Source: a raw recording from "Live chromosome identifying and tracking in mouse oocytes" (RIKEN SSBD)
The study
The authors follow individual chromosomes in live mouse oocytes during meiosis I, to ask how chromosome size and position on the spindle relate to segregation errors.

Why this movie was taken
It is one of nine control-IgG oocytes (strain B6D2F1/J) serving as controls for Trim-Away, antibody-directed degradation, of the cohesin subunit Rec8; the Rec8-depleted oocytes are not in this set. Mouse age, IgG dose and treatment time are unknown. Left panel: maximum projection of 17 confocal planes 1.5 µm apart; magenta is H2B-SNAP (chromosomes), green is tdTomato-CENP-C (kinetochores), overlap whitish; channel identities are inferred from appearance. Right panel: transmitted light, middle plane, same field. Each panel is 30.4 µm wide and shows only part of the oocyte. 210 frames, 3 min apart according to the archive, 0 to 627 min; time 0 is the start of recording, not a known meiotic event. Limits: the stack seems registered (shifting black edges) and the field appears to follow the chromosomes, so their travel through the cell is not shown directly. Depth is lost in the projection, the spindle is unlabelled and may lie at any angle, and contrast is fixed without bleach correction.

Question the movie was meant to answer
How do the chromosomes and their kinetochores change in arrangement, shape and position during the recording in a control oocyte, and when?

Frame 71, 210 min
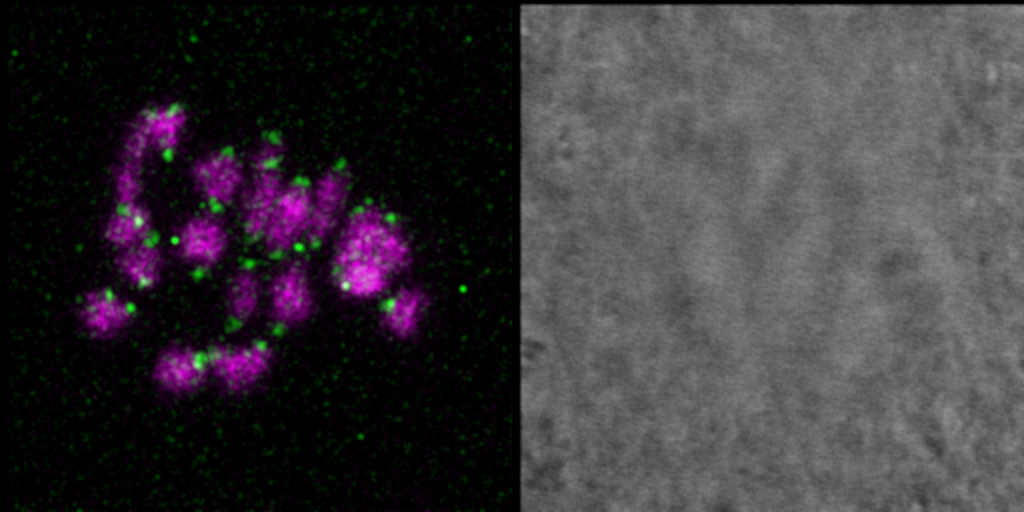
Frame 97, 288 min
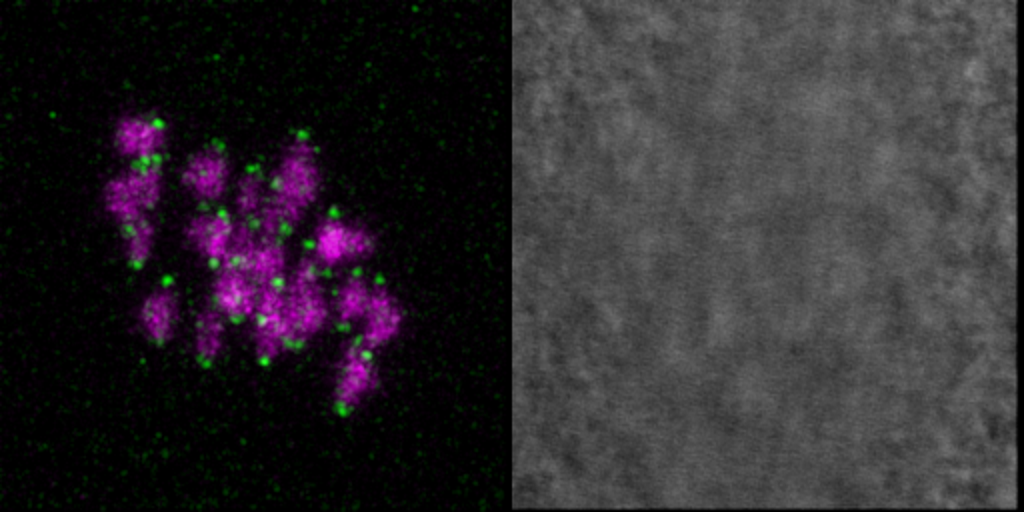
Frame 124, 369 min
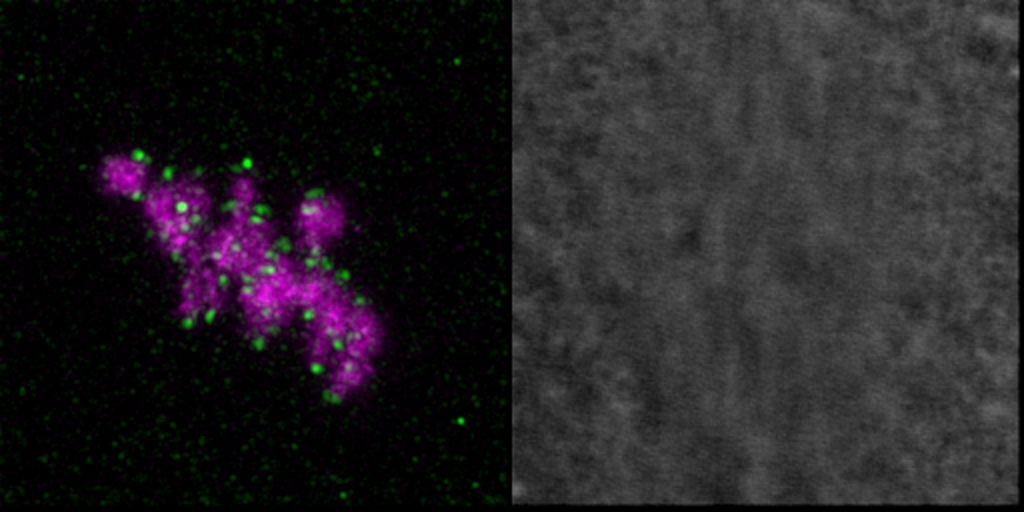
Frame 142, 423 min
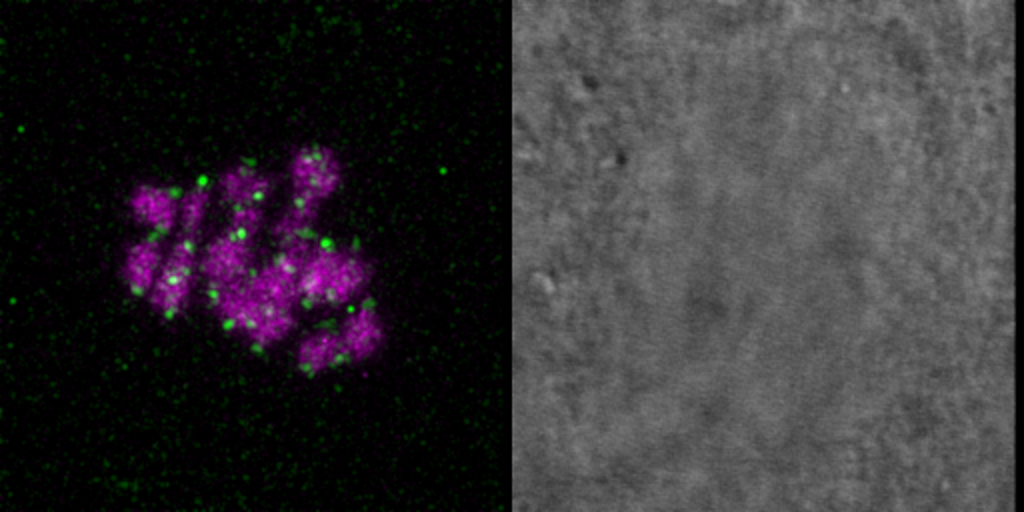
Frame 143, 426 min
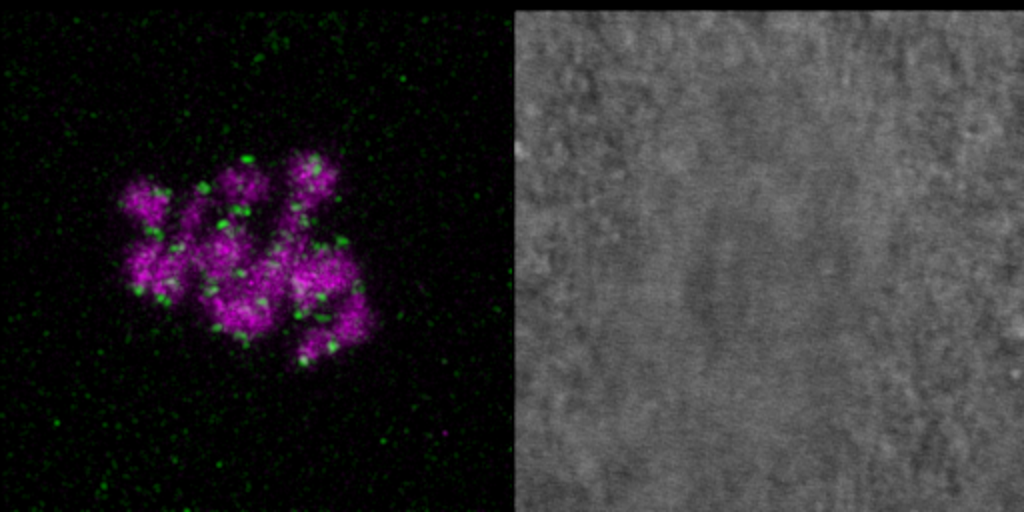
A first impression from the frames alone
A chronically stretched bivalent may be the one whose homologues separate first. A thin, dim H2B body recurs on the same flank at 210-231, 249, 285-288, 303-393 and 423 min, usually with a sharp CENP-C spot at one or both tips, while most other bivalents stay thick or rounded. At 429 min a slender body in this region shows a gap in its H2B strand, and its outer part moves outward at 432 min, just before the rest part at 435-438 min. If it is one bivalent throughout, hours of overstretch preceded its early release, suggesting a weak link such as a single distal crossover or reduced arm cohesion, or greater sensitivity to rising separase. Identity across crowded frames (especially 393-423 min) is unproven, and overlapping neighbours could imitate a strand.

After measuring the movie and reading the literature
A long-stretched chromosome pair may part first
In one of three control mouse egg cells that divided, a thin chromosome pair on the flank looked parted one or two frames (3 to 6 minutes) before three neighbours, but its movement was no larger than ordinary jitter, its identity is unproven through a crowded stretch, and the other two cells did not show it.

In meiosis I each bivalent, a pair of homologous chromosomes, is pulled to both poles until cohesin on its arms is cut. The claim is that one thin bivalent was stretched for hours and then parted first. It needs three things: one identity throughout, a real lead in 3D, and a repeat elsewhere. The first two cannot be settled from a maximum projection, and the third came out against it: 0 of 2 other control oocytes that divided show it. A third had not divided when its movie ended.

The stretched body is there. It can be followed by eye from 219 to 345 min, with a median projected length of 6.1 um in 30 frames, against 2.9-5.4 um for thirteen comparator measurements. A second slender body of 5.0-5.7 um coexists with it. Between about 348 and 390 min the chromosomes crowd together, and only a recurring lower tip links the two parts of the track. From 393 to 426 min the length is 6.3-8.2 um.

The parting is suggestive. The H2B strand falls to 0.20 of its flanks at 429 min and 0.13 at 432 min, and by 435 min the whole set has opened. Ten measurements on other bodies gave 0.60 or more. Three of three measurable neighbours did not lengthen between 429 and 432 min, while this pair went from 8.1 to 9.0 um.

Several measurements weaken it. The pair was already 8.2 um at 417 and 423 min. Its upper kinetochore moved 1.44 um between 429 and 432 min, more than the 0.36-0.78 um of six neighbouring kinetochores, but within mismatches seen across the set before anaphase. The lower kinetochore overlaps a neighbour's. A gap as deep at 324 min closed 3 min later, so a gap is not release.

The projection could have produced the result: hidden pairs may have parted at the same time, tilt changes apparent length, and overlap can imitate or conceal a strand.

Mechanism is untested. The upper dyad has less H2B than seven other isolated bodies, which hints at a small chromosome. A pair drawn out to little overlap would look parted first without weaker cohesion or greater separase sensitivity.

The nearest work opened is PMC4507009, which describes far more stretched bivalents in aged oocytes that become univalents. What is left as new is only the order of parting, seen in one of three dividing oocytes. The source paper could not be opened. Tracking every pair in the 3D stacks of all nine controls would decide it.

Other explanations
1. Visibility bias: other bivalents part at 429-432 min but are hidden in the projection. For: most of the set overlaps; only three neighbours could be measured. Against: those three do not lengthen and the whole set opens only at 435 min. About 30%.
2. Identity swap: the parting body is another slender bivalent, such as the one at the top in frames 121-123. For: two slender bodies coexist and 117-130 is crowded. Against: a lower tip recurs in the same place. About 30-35%.
3. Not yet released at 429-432 min, only thin chromatin below detection or a fluctuation. For: reversible gap at 324 min, step within jitter, published H2B-free stretched bivalents that may still be connected. Against: the gap deepens over three frames and never closes. About 40%.
4. Weaker local cohesion or greater separase sensitivity: not measured; about 10%.
5. Premature univalents: no independent oscillation seen, homologues go apart with anaphase; under 5%.
The rivals overlap, so figures do not add to 100.

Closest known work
PMC4507009 (Sakakibara 2015; passages opened), nearest. Same: BDF1 mouse oocytes, 3-min CENP-C/H2B imaging, stretched bivalents with no H2B in the middle that may stay connected, oriented for up to 233 min. Different: aged oocytes, over 12 um in 3D, becoming oscillating univalents and missegregating; here the projected length before anaphase is at most 9.0 um and no oscillation was seen. Left as new: order of parting at anaphase after long stretch, which the passages read do not discuss.
PMC13192740 (preprint, main text read in large part). Same: arm cohesion strength affects how homologues part. Different: reports lagging and chiasma positions, not which pair parts first.
PMC12618256 (opened by keyword; only references matched): REC8 degradation; nothing found on stretch or parting order.
PMC4755749 and PMC5347135 (abstracts only, a check, not opened): bivalent disintegration and larger kinetochore distance in human oocytes.

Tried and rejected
H2B gap as proof of separation: rejected, it closed again after frame 109. Outward step as an outlier: rejected, rank 2 of 41 and within earlier mismatches; this nearest-neighbour test is crude, since appearing and vanishing spots widen its range, and it does not clearly flag even full anaphase (145 to 146 maximum 2.53 um). Lower body at 139-145 as simply S's lower homologue: rejected, it has kinetochores at both ends. Kinetochore lengths for frames 140-143 in a check used a wrong crop scale and are replaced by a check. Bleaching as cause of the gap: whole-set H2B changed only from 295 to 307 (x10,000) between 140 and 145. Not possible here: 3D kinetochore tracks, crossover or cohesin staining, the other six control oocytes.

